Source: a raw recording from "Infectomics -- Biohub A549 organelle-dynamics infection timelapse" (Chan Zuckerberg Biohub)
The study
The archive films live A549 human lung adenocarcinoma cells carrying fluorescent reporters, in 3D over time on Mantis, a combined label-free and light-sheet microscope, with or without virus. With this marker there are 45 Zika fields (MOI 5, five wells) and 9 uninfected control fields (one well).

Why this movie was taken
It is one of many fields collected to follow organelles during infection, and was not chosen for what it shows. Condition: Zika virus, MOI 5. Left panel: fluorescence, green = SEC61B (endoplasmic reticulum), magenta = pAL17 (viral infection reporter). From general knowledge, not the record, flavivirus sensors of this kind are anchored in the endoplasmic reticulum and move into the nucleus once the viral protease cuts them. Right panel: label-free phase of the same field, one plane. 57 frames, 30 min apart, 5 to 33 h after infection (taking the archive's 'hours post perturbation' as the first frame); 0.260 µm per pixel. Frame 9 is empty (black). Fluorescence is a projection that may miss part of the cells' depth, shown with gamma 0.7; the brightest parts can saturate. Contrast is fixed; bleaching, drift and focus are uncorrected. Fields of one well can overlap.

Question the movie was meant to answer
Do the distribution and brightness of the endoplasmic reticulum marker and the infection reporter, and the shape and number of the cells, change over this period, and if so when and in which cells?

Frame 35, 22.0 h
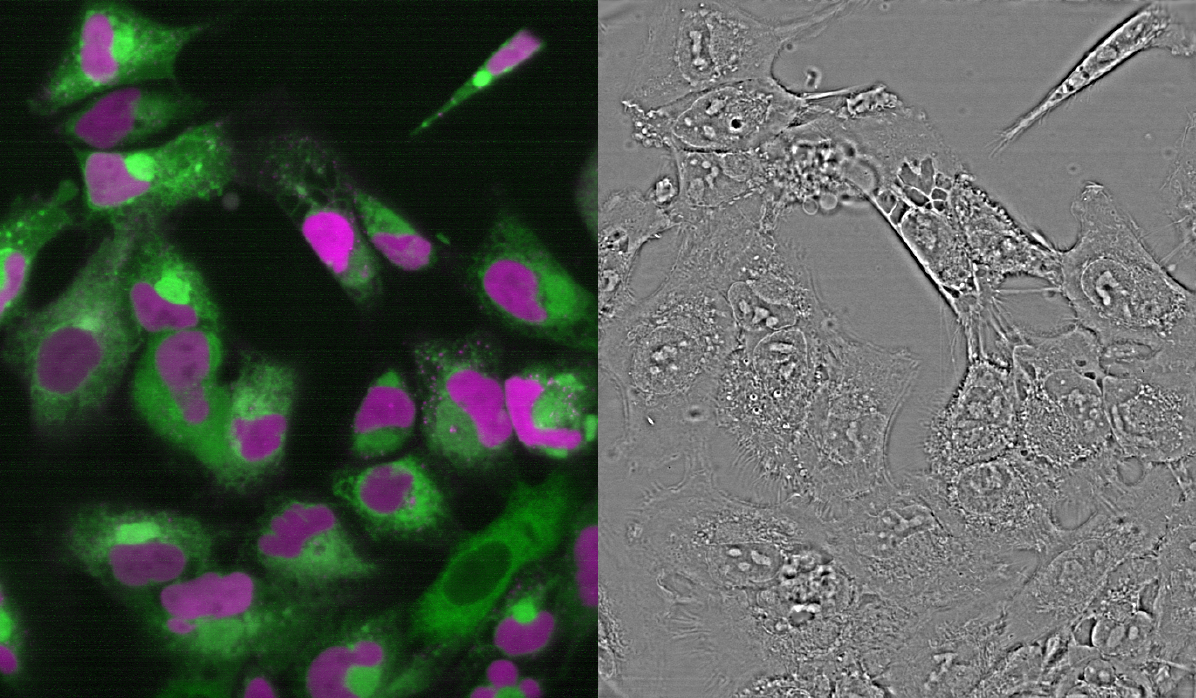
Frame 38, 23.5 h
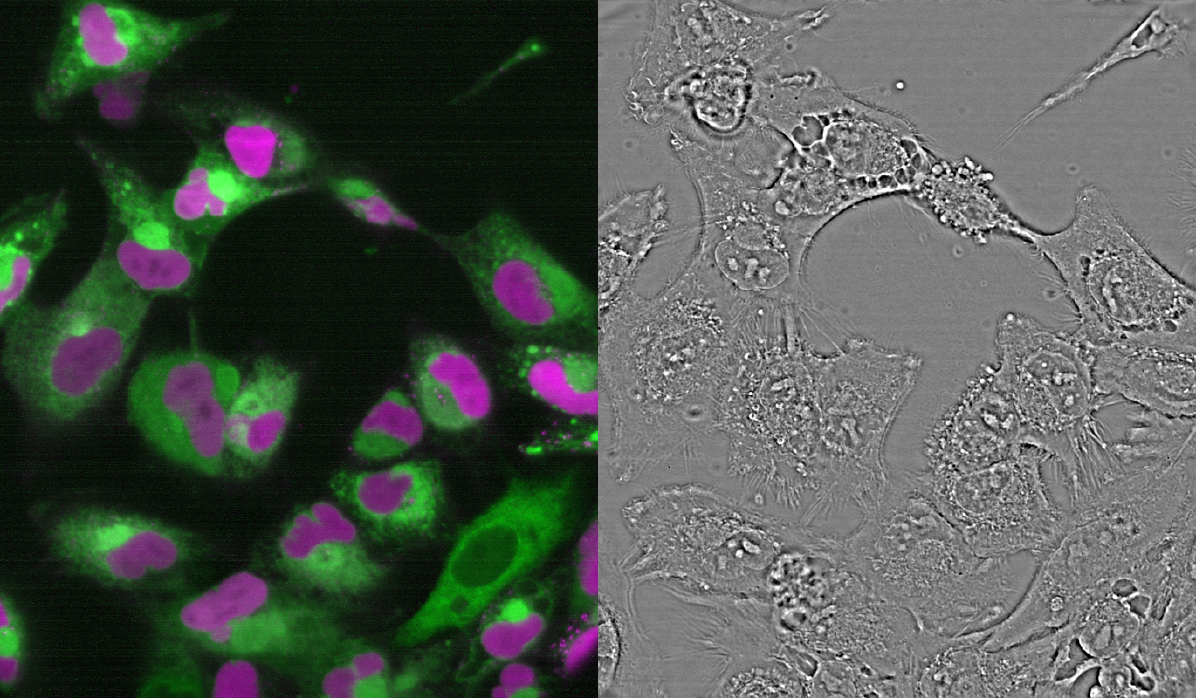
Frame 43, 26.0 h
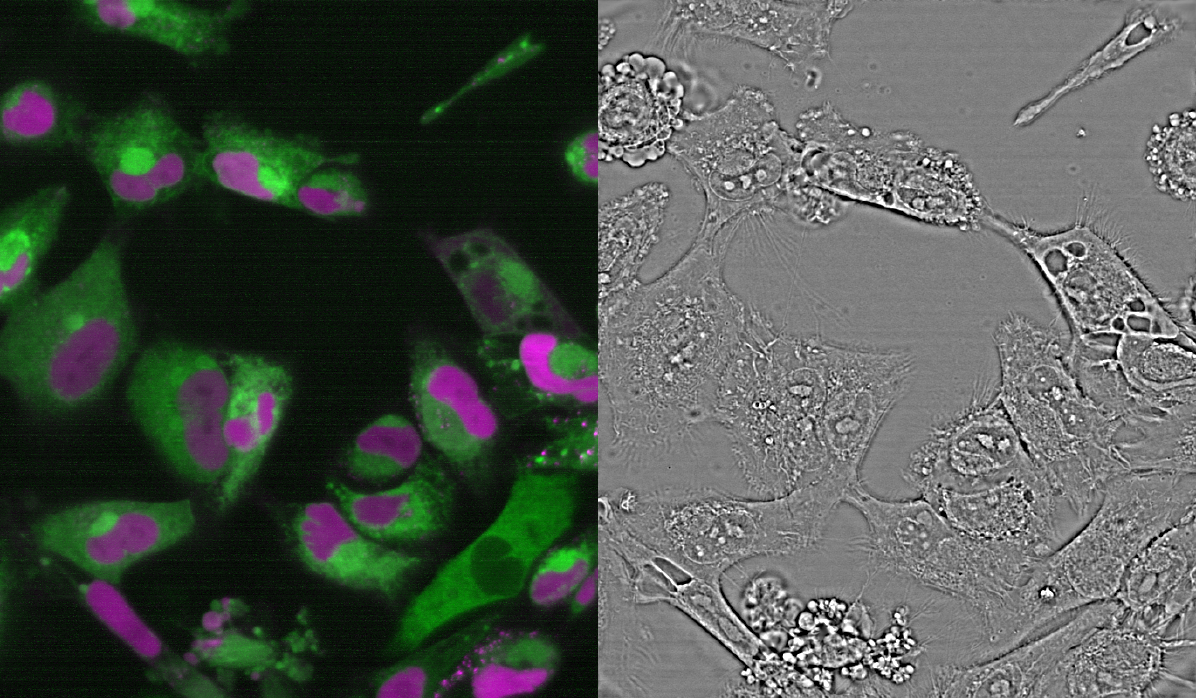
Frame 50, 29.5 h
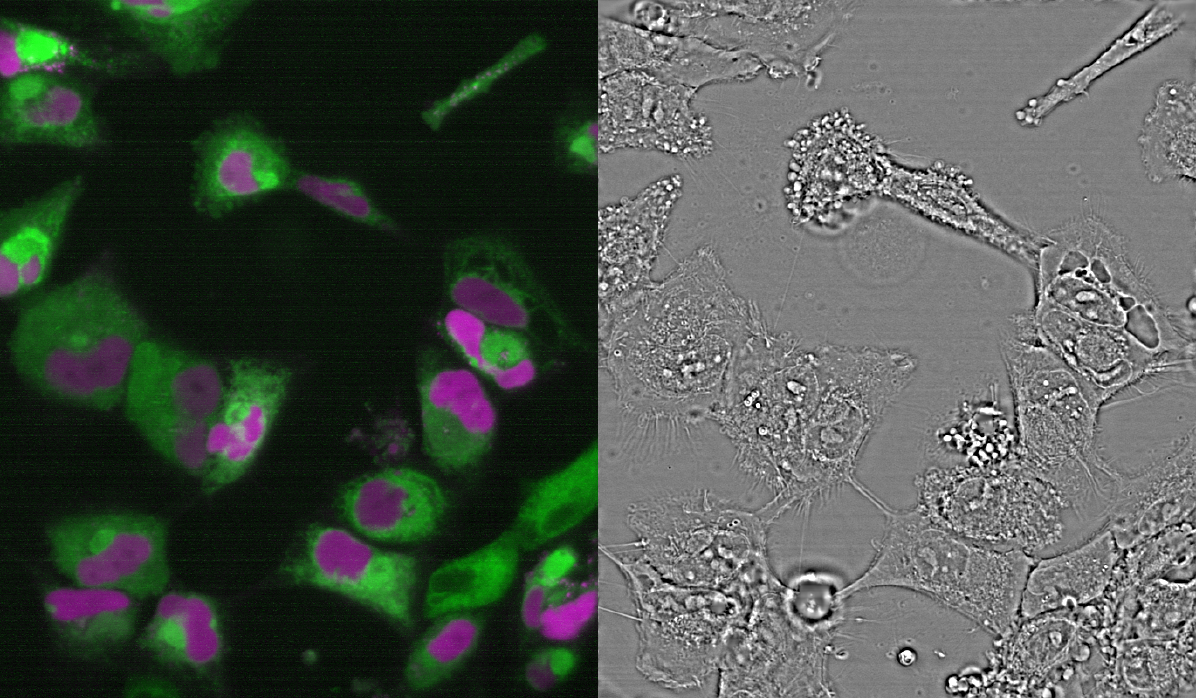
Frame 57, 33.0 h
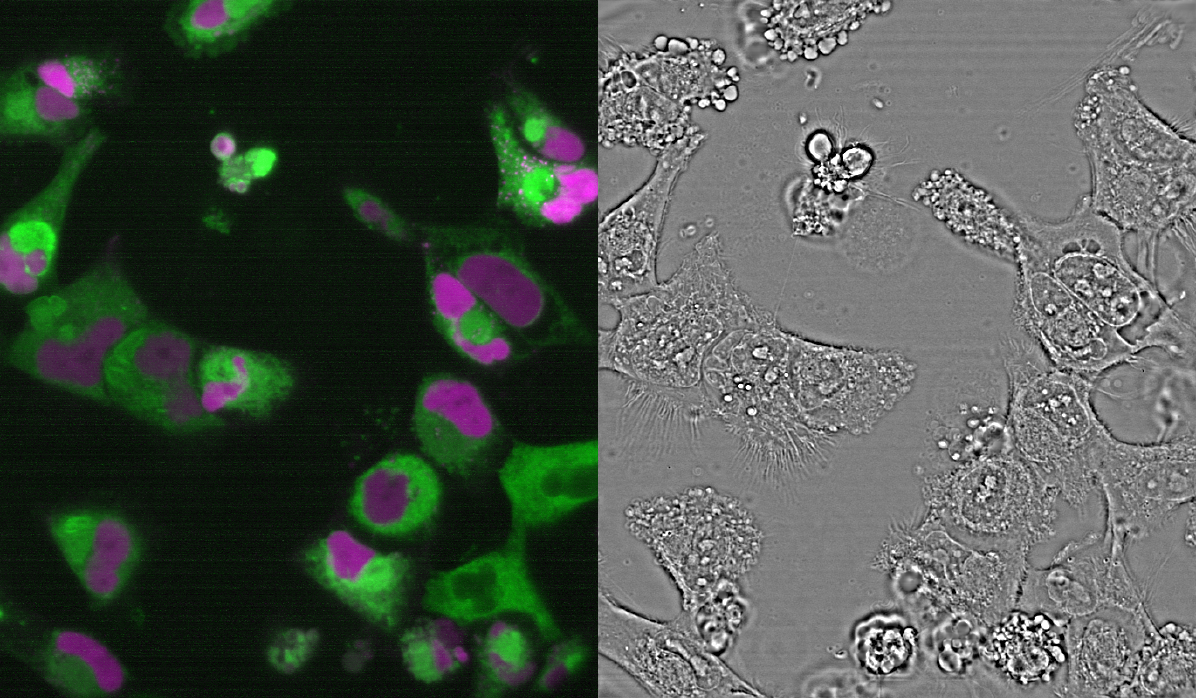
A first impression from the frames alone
Vacuolation and nuclear reporter loss begin together under a taut tether, and both partly recover. Seen: at 23.5-25 h a drawn-out companion is linked to this cell by a thin tether. Over the same hour its nuclear pAL17 falls, faint reporter appears in the cytoplasm, and clear vacuoles spread. Nuclear reporter partly returns from 26.5 h, vacuoles shrink by 30.5-33 h, and the cell lives. The notes treat vacuoles and nuclear leakage separately. Inference: one sublethal injury, perhaps mechanical pulling or a plasma-membrane breach with ion influx, could have opened the nuclear envelope and swollen the endomembranes, followed by repair. A virus-triggered vacuolation that incidentally strains the nucleus is also possible.

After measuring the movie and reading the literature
Nucleus leaks, then refills, in a vacuolated cell
In one Zika-infected cell, clear vacuoles appeared and within half an hour the nucleus spilled its fluorescent reporter into the cell body, then refilled to about half its old brightness while the cell lived on; what caused it was not tested.

Tests of cause could not be run: no second nuclear marker, no dye or calcium signal, no tether cutting. What follows is one event in one cell.

The right-hand spindle cell held its cleaved reporter in the nucleus at about eight times the cytoplasmic level until 23.5 h. Thirty minutes later the nuclear level had dropped by 60%, reporter filled the cytosol, and the ratio was about 2. The cell's total fell 14% in that step and a neighbouring nucleus was stable, so this is redistribution rather than focus or bleaching. Afterwards the total kept falling, as did whole-frame red and the cell's green signal, so conservation cannot be claimed beyond the first step. Nuclear signal was lowest at 25.5-26 h. By 28 h the ratio was back to its old value, at half the old brightness. A small regain at 24.5 h hints at two openings but is within the uncertainty of hand-placed points.

The first reader's timing needs correcting. Vacuoles are visible in phase at 23.5 h, when the nucleus is still full, and outlast the leak, shrinking at 30.5-33 h with one left. The tether is in place at 22-22.5 h and the companion is still attached after refilling. Pulling is unsupported as the trigger, though tension was not measured.

Mitosis is a serious rival, because this reporter also spreads when the envelope breaks down at division: four of eight screen hits were mitotic entries. Those show granular chromatin and round up. The target keeps nucleoli and an ER rim for about 1.5 h and neither rounds nor divides. The rim is unclear at 26 h, so slippage is not excluded. Leakage through altered pores is also open.

Vacuolation alone is not enough: of at least four vacuolated infected cells looked at, one leaked and three kept bright nuclei, two of these judged by eye. No second leak-and-refill was confirmed in four other fields, but most screen hits without a cytoplasmic rise were not inspected, one B4 cell was not followed to its onset, and uninfected nuclei are too dim to test.

The unknown projection makes totals and areas rough; it would not fill a whole cytosol with reporter. Nuclear rupture and repair is well known from abstracts. The nearest paper opened, PMC5850402 (passages), uses a similar sensor in Zika-infected A549 cells and does not describe this in what I read. What is left as new is the setting, from one cell. It is a caution that a nuclear protease reporter can briefly look uncleaved in an infected cell.

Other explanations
The first four concern what happened to the nucleus; the last three what triggered it, so the two sets do not add up together.

1. Attempted mitosis with slippage, about 12%. For: envelope breakdown spreads this reporter and mitotic entries look alike in red at one frame; rim unclear at f43; a single, later larger nucleus. Against: no rounding or division; nucleoli and rim at f39-42, while the mitotic entries inspected show coarse granular chromatin and round up.
2. Pore leakage or failed import without rupture, about 15-20%. For: published nucleoporin alteration by viral protease. Against: fast loss, later reversed while infection continues. Not separable here.
3. Focus, projection depth, saturation, bleaching or gamma, below 3%: neighbour stable, cytosol rises, ER sharp.
4. Reporter turnover, adding to the later decline of cell total, likely as a contributor. It cannot produce the sudden cytosolic rise.
5. Trigger: one plasma-membrane wound causing vacuoles and leak, about 10%. For: close timing, falling total. Against: cytosolic reporter stays visible for about 3 h. No dye or calcium readout.
6. Trigger: pulling by the tether, about 10%. Tether precedes the event by 1-1.5 h and outlasts it; tension not measured.
7. Trigger: none shared; common vacuolation and an independent opening coincide, about 50%. 3 of at least 4 vacuolated cells did not leak.

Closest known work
Nearest opened: PMC5850402 (passages only): NLS-GFP protease reporter in live Zika-infected A549 cells. Same sensor principle and cell type; the passages read describe movement into the nucleus and time to death, not loss and return of nuclear signal or vacuoles. PMC7354628 (passages only): Zika/dengue protease alters nucleoporins; distended envelopes and kidney-shaped nuclei in Zika infection. Differs: no acute reversible leak in the passages read.

Not opened, abstracts only: PMC4962089: repeated spontaneous nuclear ruptures with transient mixing in lamin A/C-deficient cells; the same kind of event, no virus. PMC8657813: interphase rupture and ESCRT/BROX repair under cytoskeletal force. PMC9640912: dengue reporter with live ER remodelling. PMC11599563: delayed vacuolation after hypotonic swelling and ion loss. PMC11581322: transient vacuolation in BK polyomavirus entry.

LEFT AS NEW: only the setting, one reversible nuclear leak in a living, vacuolated, Zika-infected cell. The leak and return themselves are a known kind of event.

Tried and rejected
Automated screen for nuclei losing over 40% in one frame with a rise in the surrounding ring, in the main and four other movies, 505-845 nucleus-frames each. It gave 8 ring-rise hits: the target (main f38); 4 mitotic entries (main f21; A3 f28, f35; B4 f17); 2 hits at small cells of about 1000 px, one inspected and read as overlap (main f48) and one not inspected (A3 f46); and one edge hit not inspected (B3 f51). Of 85 hits without ring rise, 6 were inspected: one more mitosis (A3 f31), blebbing deaths, cells moving away; the remaining 79 were not. So "no second leak" covers inspected hits only. The screen starts at f12, ignores low-solidity nuclei and misses dim cells. A B4 cell (f40-52) with diffuse dim reporter and ER-lined inclusions was not followed to its onset and could be a second case. Automatic nuclear outlines at f42-44 included cytoplasm and were replaced by hand-placed discs.

Projection: its type and depth are unknown. Missing depth could dim a nucleus or change its apparent area, and makes totals, N/C and the 124-to-252 µm² area change rough. It would not fill the whole cytosol with reporter. Display gamma was undone; no frame averaging was applied.

